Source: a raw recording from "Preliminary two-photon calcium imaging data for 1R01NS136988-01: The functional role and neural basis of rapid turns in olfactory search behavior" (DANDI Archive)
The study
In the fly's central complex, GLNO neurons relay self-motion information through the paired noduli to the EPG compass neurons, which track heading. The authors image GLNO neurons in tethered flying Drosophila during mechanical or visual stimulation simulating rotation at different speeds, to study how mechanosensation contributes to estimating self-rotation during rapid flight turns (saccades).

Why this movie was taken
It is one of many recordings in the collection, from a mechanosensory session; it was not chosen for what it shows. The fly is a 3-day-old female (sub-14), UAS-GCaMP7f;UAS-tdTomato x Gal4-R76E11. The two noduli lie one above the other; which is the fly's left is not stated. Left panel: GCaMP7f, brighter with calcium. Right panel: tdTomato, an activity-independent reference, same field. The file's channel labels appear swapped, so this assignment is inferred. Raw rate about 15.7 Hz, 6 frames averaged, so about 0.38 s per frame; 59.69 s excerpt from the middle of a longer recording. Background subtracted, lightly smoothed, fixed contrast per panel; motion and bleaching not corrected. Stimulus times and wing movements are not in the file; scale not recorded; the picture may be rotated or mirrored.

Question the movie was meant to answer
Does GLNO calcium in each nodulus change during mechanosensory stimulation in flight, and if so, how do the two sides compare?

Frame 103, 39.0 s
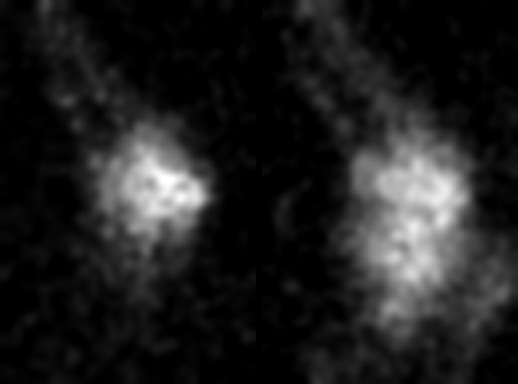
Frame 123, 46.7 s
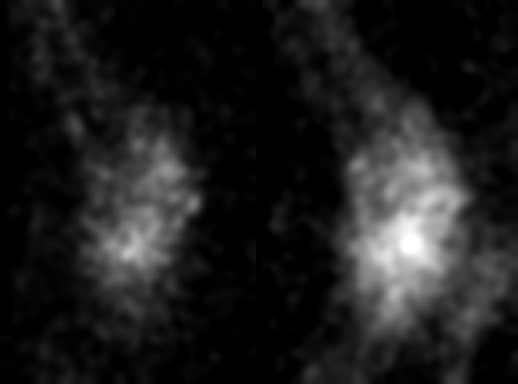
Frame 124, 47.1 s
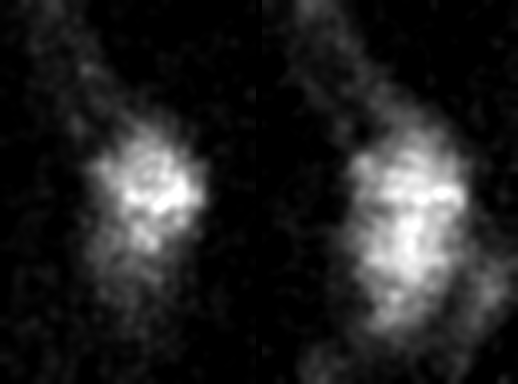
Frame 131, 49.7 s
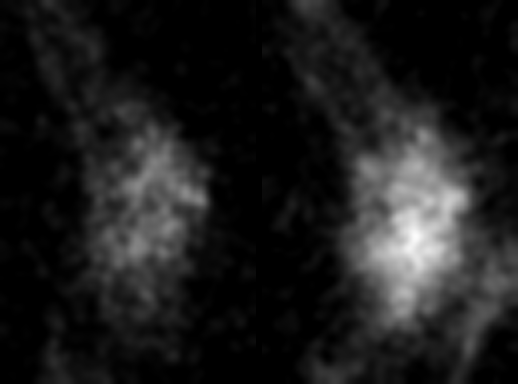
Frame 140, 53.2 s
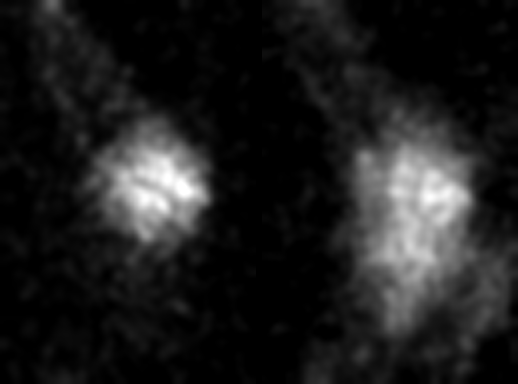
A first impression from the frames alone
Opposition breaks down: the lower nodulus stays active beside strong upper activity. At 42.5-43.6 and 48.2-49.4 s the lower nodulus holds roughly its balanced-state GCaMP7f level while the upper is mostly near its plateau, and at 50.9 s both are clearly bright. At 52.8-54.3 s a similar upper level comes with a nearly silent lower side. The same upper output therefore goes with different lower states. This argues against simple steady mutual inhibition and suggests a second, shared signal (for example flight state, arousal or translation) or separately timed inputs. The signal at 42.5 s extends into the deep part of the lower nodulus, so spillover from the border is not the whole explanation.

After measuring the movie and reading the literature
Opposed brain turn signals are sometimes on together
Two mirror-image groups of turn-signalling neurons in a tethered flying fly usually alternate, but in one clear episode of about two seconds and a few briefer moments both were bright together, and whether they truly fired together or switched too fast to be resolved is unknown.

The tests that would decide the cause, alignment with wing stroke and stimulus and a look at the raw 15.7 Hz frames, cannot be run on this file. A test I could run came out partly against: the sustained joint state does not repeat in the other movies.

GLNO neurons bring self-motion signals to the paired noduli and contact the P-EN cells that shift the compass. Here the two sides mostly oppose each other (r=-0.62; sum variance a quarter of difference variance). The observation is that the lower side sometimes stays bright beside a bright upper side.

That is in the pixels. At matched upper GCaMP (363 vs 367), the deep lower nodulus reads 85 in the chosen co-active frames and 51 in later upper-only frames. The difference image has the lower nodulus's shape. tdTomato, corrected with a coefficient from the other nodulus, differs there by 2.2%, so the ratio remains 1.65. Noise, spill and lateral movement do not explain it.

It is narrow, however. Of 9 co-active episodes in this movie, 7 touch a switch of dominance; over all six movies 19 of 22 do. Only frames 112-116, 1.9 s, are both long and away from a switch. The same fly's second movie has 11 co-active frames, sub-22 has 7, sub-07 has 3, sub-09 and sub-29 none, with no episode of four frames.

Could processing have made it? Six-frame averaging alone could not: a linear mixture predicts 46-57 where 80-99 is seen. Alternation every 0.1-0.2 s through a saturating indicator could, in simulation. Excerpting cannot create it but leaves its frequency unknown. A single plane cannot fully exclude axial movement.

Does it break a one-variable see-saw? Twenty-five of 780 pairs of slowly changing frames differ in the same direction on both sides, which a steady opponent code forbids. But they arise from two brighter episodes, vanish with a stricter steadiness rule, and number 2 of 741 in the replicate. Both sides are also low together in four other flies (9-25 frames).

So the observation stands, and the interpretation is partly supported. Strict steady mutual exclusion is hard to fit to one episode, but weak inhibition, separate timing or hidden fast alternation would serve as well as a shared signal. Nothing here identifies flight state, arousal or translation.

The nearest paper opened is P-EN imaging and recording in walking flies: flip-flopping noduli, mirror-symmetric yet overlapping tuning. Overlap in this pathway is therefore expected. What remains new is one sustained episode in GLNO during flight, so I score it low to moderate.

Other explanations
1) Rapid left-right alternation hidden by indicator kinetics plus six-frame averaging (about 30%). Linear averaging of pure states alone fails: predicted deep-lower 46-57, observed 80-99. But simulated alternation with 0.1-0.2 s half-periods through a saturating indicator gives, for example, upper 0.92, lower 0.68, sum 1.60 with little frame-to-frame ripple, like frames 112-115. Parameters were mine, not fitted. Against: visible switches in this fly average one per about 1.5 s (41 in 59.7 s). Not excluded.
2) Carry-over at switches, from indicator decay or a switch inside one averaged frame (about 10% for 112-116, the likeliest account of most other episodes): 19 of 22 episodes in all movies touch a switch. Against for 112-116: a side can lose about 70% of its scaled signal in one frame, yet lower stays at 0.67-0.76 for four frames.
3) Upper indicator ceiling along one opponent curve (about 5-10%): explains horizontal spread at the plateau, but not concordant pairs, which are few.
4) Spillover, tissue motion, focus or bleed-through (<5%): deep ROI, difference image, cross-nodulus red correction argue against. Axial motion cannot be fully excluded.

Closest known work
Nearest: PMC5440168 (Turner-Evans 2017, opened, passages read). P-EN calcium, downstream of GLNO, flip-flops between noduli in walking flies; the difference tracks turning (R=0.65), largely indifferent to forward speed; P-EN tuning is 'mirror-symmetric yet overlapping', each side encoding both directions. Same: paired-nodulus opposition with overlap. Left as new: GLNO rather than P-EN, flight rather than walking, and one sustained episode with variable lower activity at matched upper activity.
PMC9477501 (connectome, opened, passages): GLNO (4 cells) feed PEN in the noduli, with recurrent connections back. Anatomy only.
PMC10175609 (locust optic flow, opened, passages): GLNO/TN cells as possible asymmetric rotation inputs; cites speed-coding TN inputs in bees. No GLNO recordings in the passages read.
PMC7793622 (airflow, opened, passages): LNa, another nodulus input, is tuned to airflow direction. Different cell type.

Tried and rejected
Rejected: border spillover (deep ROI, difference image), lateral drift, pixel noise (split halves), linear frame-averaging blur, duplicate frames, display saturation. Weakened: focus change (cross-nodulus bleed correction, fibre red 538 vs 515, fibre-sum r=-0.33). NOT rejected: fast alternation with a compressive indicator; switch carry-over for most episodes. Withdrawn from my first version: recurrence of a sustained joint state in the same fly, variation between flies over tens of seconds, and reading the same-sign second component as a common signal (its basis in sub-09 and sub-29 was not tested). First registration script failed and was replaced.

